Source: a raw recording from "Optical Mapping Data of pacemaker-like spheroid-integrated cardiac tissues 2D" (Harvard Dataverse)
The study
Engineered sheets of neonatal rat ventricular cardiomyocytes (the sink) are joined to pacemaker-like spheroids (the source) and imaged by calcium optical mapping. The 2D collection has four recordings, each with a different source/sink pairing, to compare modified sources and sinks with a wild-type/wild-type control.

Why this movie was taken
It is the pairing of an HCN4 source (HCN4 is a pacemaker channel) with a Kir sink, presumably carrying added Kir2.1 inward-rectifier channel. Two rectangular sheets lie one above the other, each with a neck and round pad at right (inferred spheroid site); one condition is given for the whole field. Left: raw fluorescence, gamma 0.8. Right: dF/F of the same field, black 0 to white 0.22, brighter meaning higher calcium; indicator unknown. 600 frames, 20 ms apart, cover 15 to 27 s of a 30 s, 200 Hz recording; each averages 4 camera frames. No stimulus is recorded (inferred unpaced). Pixel size is unknown. dF/F is smoothed and uses a running 3 s baseline, without camera-offset or motion correction, so movement can alter edges; glow outside the tissue is probably scattered light.

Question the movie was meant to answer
Is there calcium activity in the sheets or round pads during this excerpt, and if so, where and when does it occur, and do the two tissues behave alike?

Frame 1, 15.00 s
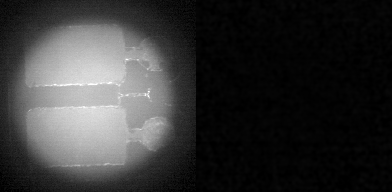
Both cardiomyocyte sheets show no calcium rise at this moment: dF/F is dark throughout the sheets, necks and pads. One frame reports only the lack of a rise above baseline, not the absolute calcium level. The glow in the raw view is baseline indicator fluorescence from cell-covered areas, so it shows where tissue lies, not that it is firing. A dim gap separates the two sheets, crossed at the pad end only by a thin bright strand. In sister recordings with the same layout, the two tissues beat at different rates, so this strand is probably no conducting bridge and each sheet could keep its own rhythm. Each sheet narrows into a neck leading to a round pad, the probable spheroid site; the lower pad looks fuller and more textured, the upper fainter, though it lies near the edge of the illumination.

In cardiac cells generally, HCN4 carries an inward current that depolarises the membrane between beats. If a source reaches threshold, gap junctions pass current to its neighbours, L-type channels open, and the sarcoplasmic reticulum releases calcium, which SERCA then pumps back. Added Kir2.1 would hold the sheet near a negative resting potential, quieting its own automaticity but also draining current from the source. The neck sharpens this mismatch, because few cells must excite many.

The test is whether the pads can drive these sheets. One quiet frame cannot distinguish a pause between beats from lasting silence or failed conduction.

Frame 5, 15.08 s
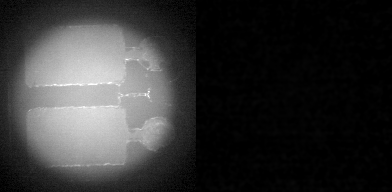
Both sheets and both pads stay quiescent for these 80 ms: dF/F shows only faint, shifting noise, with no patch that persists or spreads from a pad through its neck. In the wild-type pairing of this set a calcium transient stays above half its height for about 0.5 to 0.7 s, so a beat already under way, or the early tail of a recent one, should have been visible. A signal confined to a few cells could still be missed.

HCN4 current may be slowly depolarising the source cells, while Kir2.1 probably holds the sheet cells near the potassium equilibrium potential. Neither process need raise calcium before threshold, so this recording cannot show them directly.

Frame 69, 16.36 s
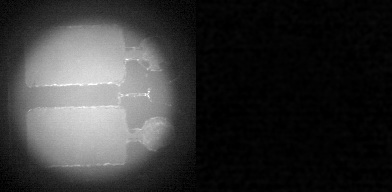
Both sheets and both pads remain quiescent for another 1.28 s: dF/F stays at shifting noise throughout, and the raw view shows no contraction tugging on the sheet edges or necks. A sheet-wide calcium transient lasting a few hundred milliseconds should have shown up, so any regular rhythm here must be slower than about 45 beats per minute. That alone says little about Kir2.1, because in the wild-type pairing of this set one tissue fires only every 2.3 to 3.5 s and the other once in 12 s. It says more about the source: HCN4 pads joined to wild-type sheets fire about 100 to 110 times a minute, so a source working like those would already have fired at least twice.

The pads are informative too. If a source were firing but failing to excite its sheet, calcium would flash in the pad and die out at the neck. No such flash appears, so exit block has no support yet. More probably the sources have not reached threshold, either because their HCN4 drive is weak or slow, or because the coupled sheet drains their depolarising current.

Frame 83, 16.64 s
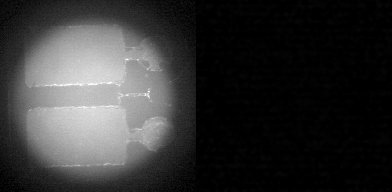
Neither the sheets nor the pads fired during these 280 ms: dF/F holds only shifting noise, and the sheet edges, necks and pads do not visibly twitch. The silence now totals 1.64 s, so any regular sheet-wide rhythm must be slower than about 37 beats per minute.

The two tissues still behave alike, but shared silence says nothing about whether they are coupled, since two separate preparations at rest would look the same. Underneath, Kir2.1 is probably still clamping the sheet cells near rest while any HCN4 current in the sources stays below threshold. A slow pause between beats remains as plausible as lasting quiescence. A gradual diastolic calcium rise over seconds could also go unseen, because the running baseline would partly absorb it.

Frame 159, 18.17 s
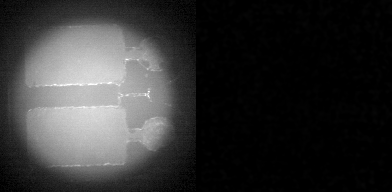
Both sheets and both pads stay quiescent for another 1.53 s: dF/F holds only shifting noise, and the sheet edges, necks and pads show no twitch. The observed silence now totals 3.17 s, so any regular sheet-wide rhythm must be slower than about 19 beats per minute. An ordinary pause between beats is still possible, since a wild-type tissue of this set can rest for 3.5 s between beats. The silence is far outside the rhythm of HCN4 pads on wild-type sheets, which rest about 0.6 s or less.

Underneath, the sheet cells are probably still held near rest by Kir2.1, and the pads give no sign that their HCN4 current is bringing them to threshold. The silence cannot separate weak sources from sources loaded down by the sheet, nor show that the cells are excitable at all, since no stimulus tests them. A transient across a whole pad would have stood out, even in the dim upper one; one confined to a few cells might not.

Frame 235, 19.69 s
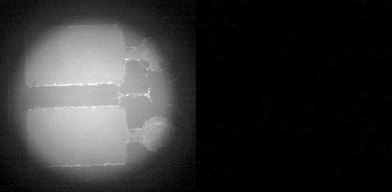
Both sheets and both pads remain quiescent for another 1.52 s, with no calcium rise above noise in any region and no twitch at the sheet edges or necks. The faint dF/F flicker in and around the upper pad is no stronger there than over the bare gap, so it is not weak cellular calcium release. The silence now totals 4.69 s, so any regular sheet-wide rhythm must be slower than about 13 beats per minute.

Kir2.1 holding the cells near rest is still the likeliest explanation, but there is another: cells that are damaged or stuck depolarised, with inactivated sodium channels, would be just as silent. A steady calcium elevation would vanish into the 3 s baseline. The raw fluorescence has dimmed by about 1% since the start, but over cells and bare gap alike, so the light or the dye is fading rather than the cells changing their calcium. The two tissues still match only in their inactivity.

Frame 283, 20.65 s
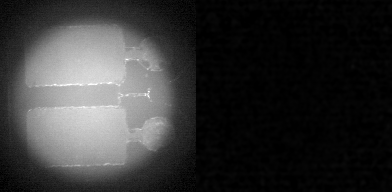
One small spot at the margin of the upper pad, on the side facing the other tissue, switches to a higher fluorescence at about 20.17 s, while both sheets and the rest of both pads stay silent. It brightens by about a tenth within some 60 ms, then keeps climbing slowly, and no neighbour follows it. This is probably one cell, or a few, raising calcium and failing to clear it, because a beat would have peaked and begun to fall by now and would have recruited the pad. An injured cell or a non-muscle cell are both candidates; a change in the detector is less likely, since the spot covers several neighbouring picture elements and keeps rising. The slight dF/F haze at the end of the interval covers cells and bare areas alike and is separate.

The tissues' silence now totals 5.65 s, so any regular sheet-wide rhythm must be slower than about 11 beats per minute. If Kir2.1 is holding the cells near rest, HCN4 need not be shut: HCN channels open on hyperpolarisation, and Kir2.1 may recruit more of their current [PMC7984617]. The source may then carry inward current that outward Kir2.1 current cancels, a stable balance rather than a slow climb to threshold. Calcium imaging cannot distinguish this from weak HCN4 expression, poor coupling or inexcitable cells.

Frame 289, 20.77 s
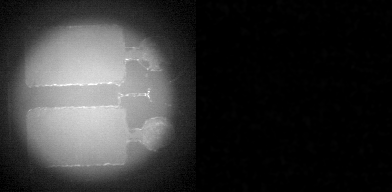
The small spot at the upper pad's margin stays raised for these 120 ms, and still no neighbouring cell joins it. A wild-type transient in this set has generally started to fall by 0.6 s after its upstroke, so the spot already looks less like a beat than like a cell holding its calcium high. Both sheets and the rest of both pads stay quiescent, with no twitch at the edges or necks. The slight dF/F haze at 20.65 s fades over tissue and bare gap alike, as expected if it was not cellular release.

The silence of the tissues now totals 5.77 s, and any regular sheet-wide rhythm must be slower than about 10 beats per minute. No sizeable transient was starting when the haze appeared, because an upstroke should have become obvious within these frames. The sheet cells are probably still held near rest by Kir2.1, with HCN4 current in the sources either balanced or too weak to reach threshold, but loss of excitability is not excluded.

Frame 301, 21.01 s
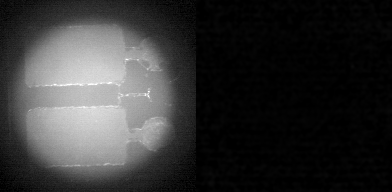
The spot at the margin of the upper pad stays bright for another 240 ms and is still creeping upward in the raw view. It has now been raised for about 0.8 s without decaying or spreading, so it is not a source cell firing a beat, whose calcium SERCA and sodium-calcium exchange would be removing by now. A cell overloaded with calcium is the likelier reading. In clusters of rat cardiomyocytes, killing one cell sends a slow, sustained calcium rise into its neighbours [PMC7771078]; nothing like that appears here, so this cell may be poorly coupled or not a myocyte.

Both sheets and the rest of both pads stay quiescent, with no calcium rise spreading through a pad, neck or sheet and no twitch at the tissue edges. The silence now totals 6.01 s, so any regular sheet-wide rhythm must be slower than about 10 beats per minute. The faint dF/F haze returns and fades over tissue and bare gap alike, so it does not report calcium. Underneath, Kir2.1 probably still holds the coupled cells below threshold, but weak HCN4 drive or lost excitability would look the same.

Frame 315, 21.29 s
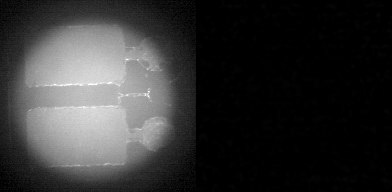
The spot at the upper pad's margin holds its raised fluorescence for another 280 ms, and no neighbouring pad cell is recruited. A propagating beat would have involved them within a few frames. The dF/F signal there flickers only because it is close to noise; the raw fluorescence of the spot is steadily high. A cell that cannot lower its calcium fits this better than a firing pacemaker cell, though an injured myocyte and a non-muscle cell cannot be told apart.

Both sheets and the rest of both pads stay quiescent, with no calcium rise spreading through a pad, neck or sheet and no twitch at the tissue edges. The silence now totals 6.29 s, so any regular sheet-wide rhythm must be slower than about 9.5 beats per minute. The faint dF/F haze thins over tissue and bare gap alike, so it again says nothing about calcium clearance. Kir2.1 probably still holds the coupled cells below threshold; nothing here separates that from weak HCN4 drive or lost excitability.

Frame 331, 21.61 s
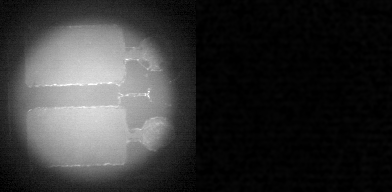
The spot at the upper pad's margin is still rising in the raw view, now nearly a fifth above its earlier level and about 1.4 s after it switched on. Its dF/F is weakening only because the running baseline is catching up with a lasting change. Cardiomyocytes generally clear a calcium transient within a few hundred milliseconds through SERCA and sodium-calcium exchange, so a rise this long means the cell is not clearing its calcium, or that the dye inside it has changed. It still recruits no neighbour.

Both sheets and the rest of both pads stay quiescent for another 320 ms, with no calcium rise spreading through a pad, neck or sheet and no twitch at the tissue edges. The silence now totals 6.61 s, so any regular sheet-wide rhythm must be slower than about 9 beats per minute. The sources therefore give no sign of reaching threshold. Kir2.1 loading remains the probable reason, with weak HCN4 drive or lost excitability not excluded.

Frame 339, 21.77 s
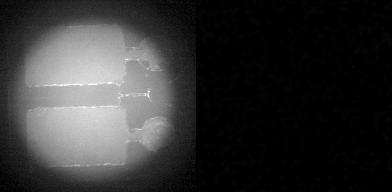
The spot at the upper pad's margin remains at its high fluorescence in the raw view, although it has nearly vanished from dF/F. The cell has not recovered: the running baseline has absorbed a rise that is now 1.6 s old. No neighbouring cells have joined it, so whatever happened there has not passed through gap junctions as a beat would.

Both sheets and the rest of both pads stay quiescent for another 160 ms, with no calcium rise spreading through a pad, neck or sheet and no twitch at the tissue edges. The silence now totals 6.77 s, so the limit on any regular sheet-wide rhythm stays near 9 beats per minute. The faint dF/F haze briefly forms fine parallel bands across tissue and bare areas alike, a pattern expected of camera readout rather than of calcium in cells. The sources are probably still below threshold, loaded by Kir2.1 current from the sheets, but this interval adds nothing to separate that from weak HCN4 drive or lost excitability.

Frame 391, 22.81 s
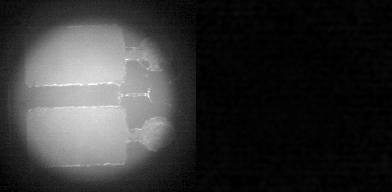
Both sheets stay without a beat for another 1.04 s, with no calcium rise spreading through a pad, neck or sheet and no twitch at the tissue edges. The silence now totals 7.81 s, so any regular sheet-wide rhythm must be slower than about 8 beats per minute. The banded dF/F haze at the end covers tissue and bare areas alike, so it is not calcium release.

Single spots behave differently from the tissue. The one at the upper pad's margin has levelled off and stays bright in the raw view, and a second has become visible inside the lower sheet, a few per cent brighter than at the start after a slow, smooth climb. The slow climb is hidden from dF/F by the running baseline. Both are probably isolated cells accumulating calcium, though slow dye changes would look similar. No wave leaves either spot, so overload, if that is what it is, touches single cells and does not explain the silence of whole sheets. Kir2.1 holding the coupled cells below threshold remains the likelier explanation, but weak HCN4 drive or lost excitability is still possible.

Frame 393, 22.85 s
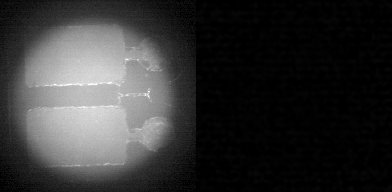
Both sheets and both pads stay quiescent for another 40 ms, with no calcium rise spreading through a pad, neck or sheet and no twitch at the tissue edges. The faint banded haze present at 22.81 s changes from frame to frame over tissue and bare areas alike, so it was not the foot of a calcium upstroke. A beat already starting then would probably have brightened the cells by now, though one beginning in the latest frame could still be too small to see.

The silence now totals 7.85 s, which leaves the limit on any regular sheet-wide rhythm near 8 beats per minute. The sources are probably still below threshold, with Kir2.1 in the sheets drawing off their depolarising current, but so short an interval cannot separate this from weak HCN4 drive or lost excitability. The two tissues still match only in their inactivity.

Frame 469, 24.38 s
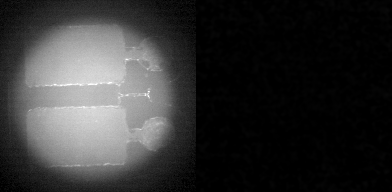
Both sheets and both pads stay without a beat for another 1.53 s, with no calcium rise spreading through a pad, neck or sheet and no twitch at the tissue edges. No beat was starting at 22.85 s, because its transient should still have been elevated at 23.11 s, when the cells remain dark in dF/F. The silence now totals 9.38 s, so any regular sheet-wide rhythm must be slower than about 6.5 beats per minute. The isolated spots at the upper pad's margin and inside the lower sheet remain bright, and a third starts to brighten near the lower sheet's end away from its pad. None sets off a wave.

The pads probably remain below threshold, with any HCN4 current offset by Kir2.1 current from the coupled sheets. Sister recordings lend this some weight: HCN4 pads on wild-type sheets fire about 100 to 110 times a minute, with the pad leading its sheet by about 30 ms, so this kind of source can drive when the sink carries no added Kir. The wild-type pairing is less decisive, as one of its tissues also rests for about 10 s. Weak sources or lost excitability in this particular preparation remain possible, and pacing it would test the latter.

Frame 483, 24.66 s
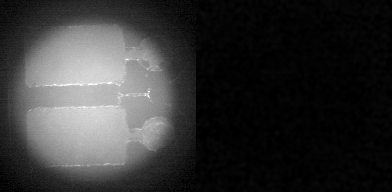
Both sheets and both pads stay quiescent for another 280 ms, with no calcium rise spreading through a pad, neck or sheet and no twitch at the tissue edges. The faint dF/F flicker changes place from frame to frame and is no stronger over cells than over bare areas, so it does not report calcium release. The silence now totals 9.66 s, so any regular sheet-wide rhythm must be slower than about 6 beats per minute.

As far as this recording can detect, activity is failing to start in the pads rather than starting there and dying at the necks. That is what sources held below threshold by Kir2.1 current from the sheets would probably look like, but weak HCN4 drive or lost excitability remains possible. The two tissues still match only in their inactivity.

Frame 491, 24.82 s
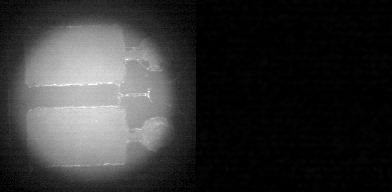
Both sheets and both pads stay quiescent for another 160 ms, with no calcium rise spreading through a pad, neck or sheet and no twitch at the tissue edges. The faint bands in dF/F at the end run across tissue and bare areas alike, so they are not the foot of a calcium upstroke. The silence now totals 9.82 s, which leaves the limit on any regular sheet-wide rhythm near 6 beats per minute.

The pads probably remain below threshold, with Kir2.1 current from the coupled sheets offsetting whatever HCN4 supplies. So short an interval cannot separate this from weak HCN4 drive or lost excitability, and the two tissues still match only in their inactivity.

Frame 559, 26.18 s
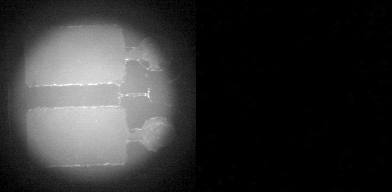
Both sheets and both pads stay without a beat for another 1.36 s, with no calcium rise spreading through a pad, neck or sheet and no twitch at the tissue edges. The silence now totals 11.18 s, so any regular sheet-wide rhythm must be slower than about 5.5 beats per minute. The dF/F haze thins toward the end over tissue and bare areas alike, so it does not report cells lowering their calcium.

The isolated spots take separate courses. The one at the upper pad's margin begins to dim slightly, the one inside the lower sheet levels off, and the one near that sheet's far end is still brightening. Their independence suggests single cells in trouble, each on its own clock, rather than a signal shared through gap junctions. The sources probably remain below threshold, with Kir2.1 current from the coupled sheets offsetting their HCN4 current. Weak HCN4 drive or lost excitability would look the same. The two tissues still match in producing no beat.

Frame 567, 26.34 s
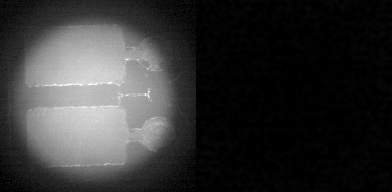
Both sheets and both pads stay without a beat for another 160 ms, with no calcium rise spreading through a pad, neck or sheet and no twitch at the tissue edges. The silence now totals 11.34 s, so any regular sheet-wide rhythm must be slower than about 5.3 beats per minute. The isolated bright spots do not visibly change in so short a time, and the upper pad keeps the same outline.

The sources probably remain below threshold, with Kir2.1 current from the coupled sheets offsetting whatever HCN4 supplies. So short an interval cannot separate this from weak HCN4 drive or lost excitability, and the two tissues still match in producing no beat.

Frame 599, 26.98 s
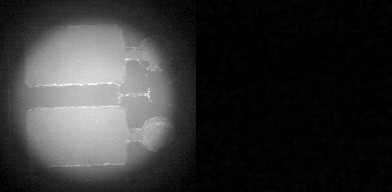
Both sheets and both pads stay without a beat for the last 640 ms of the excerpt, with no calcium rise spreading through a pad, neck or sheet and no twitch at the tissue edges. A brief dF/F rise of about 0.3% near 26.64 s covers cells and bare gap equally, so it is the light and not calcium. The silence now totals 11.98 s, so any regular sheet-wide rhythm must be slower than about 5 beats per minute.

For the movie's question, neither tissue shows a calcium beat in this excerpt; only isolated spots, one at the upper pad's margin and two in the lower sheet, end brighter than they began. The tissues behave alike in being silent, which says nothing about coupling between them. With no sign of pads firing and failing at the necks, the failure is more probably one of initiation: Kir2.1 current from the coupled sheets may be offsetting whatever the sources' HCN4 supplies. Weak HCN4 drive or lost excitability would look the same. A transient across a whole pad is hard to miss, since pad dF/F never passed 0.4% where sister pads reach 6 to 14%, but firing by a few cells could escape. Activity outside these 12 s also remains possible.

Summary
In this design, a pad of pacemaker-like source cells must depolarise to threshold and excite a large cardiomyocyte sheet through a narrow neck. In cardiac cells generally, HCN4 supplies inward pacemaker current, while Kir2.1 holds coupled cells near a negative resting potential and draws current from the source. A successful beat would release calcium in the pad, then spread through the neck and across the sheet.

Neither tissue produced such a beat. From 15.00 to 26.98 s both sheets, necks and pads stayed quiescent, with regional dF/F no higher than over the bare gap and no twitch at the tissue edges. Any regular sheet-wide rhythm must therefore be slower than about 5 beats per minute. The only changes were in isolated spots. One at the upper pad's margin switched on at about 20.17 s, rose by about a fifth in the raw view and stayed bright to the end; it left dF/F by about 21.8 s only because the running baseline absorbed it. Two others, in the lower sheet, brightened more slowly. None recruited neighbours. Kir2.1 loading probably keeps the sources below threshold, but weak HCN4 drive, poor excitability or simply a long pause would look the same.

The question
I saw no beat in either sheet or either pad at any time in this excerpt. The movie answers this clearly: pad and sheet dF/F never passed 0.4%, whereas pads in the sister recordings reach 6 to 14%. It answers less well for single cells, because dF/F hides slow or lasting rises, and the three spots show that such rises did occur. The two tissues behave alike in being silent, so their coupling and excitability remain untested. In the sister recordings, HCN4 pads drive wild-type sheets at about 100 to 110 beats per minute, far from this silence. The wild-type pairing is a weaker contrast: one tissue beats every 2.3 to 3.5 s, the other once in 12 s. Activity may also occur in the 18 s of recording outside this excerpt.

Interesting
First, neither pad flashed and then failed at its neck. Since HCN4 pads do lead wild-type sheets, by about 30 ms, this points to beats that fail to start when the sink carries Kir. Earlier spheroid work proposed Kir2.1 overexpression to quiet such sheets [PMC6864514]. I am confident of the absence and unsure of the cause, with one preparation. Cutting the neck, or blocking Kir2.1 with low-dose barium, should release a loaded source; pacing the sheet would test whether it is excitable.

Second, the upper pad's bright spot jumped within about 60 ms and then held for nearly 7 s, much longer than a beat. A cell losing control of its calcium is my best guess; a stray cell beside a pad brightens similarly in the HCN4 and wild-type pairing. In rat cardiomyocyte clusters a dying cell raises calcium in its neighbours [PMC7771078], which was not seen here, so the cell may be uncoupled or not a myocyte. A membrane-integrity dye with troponin staining would decide.

Third, the lower pad looks fuller and more textured, while the upper is fainter and has a dark notch where it meets its neck, seen at 19.69 and 26.98 s. The upper source may hold fewer cells or join its sheet poorly. My confidence is low, because it lies near the illumination edge. Nuclear, troponin and connexin-43 staining would show cell number and contact.

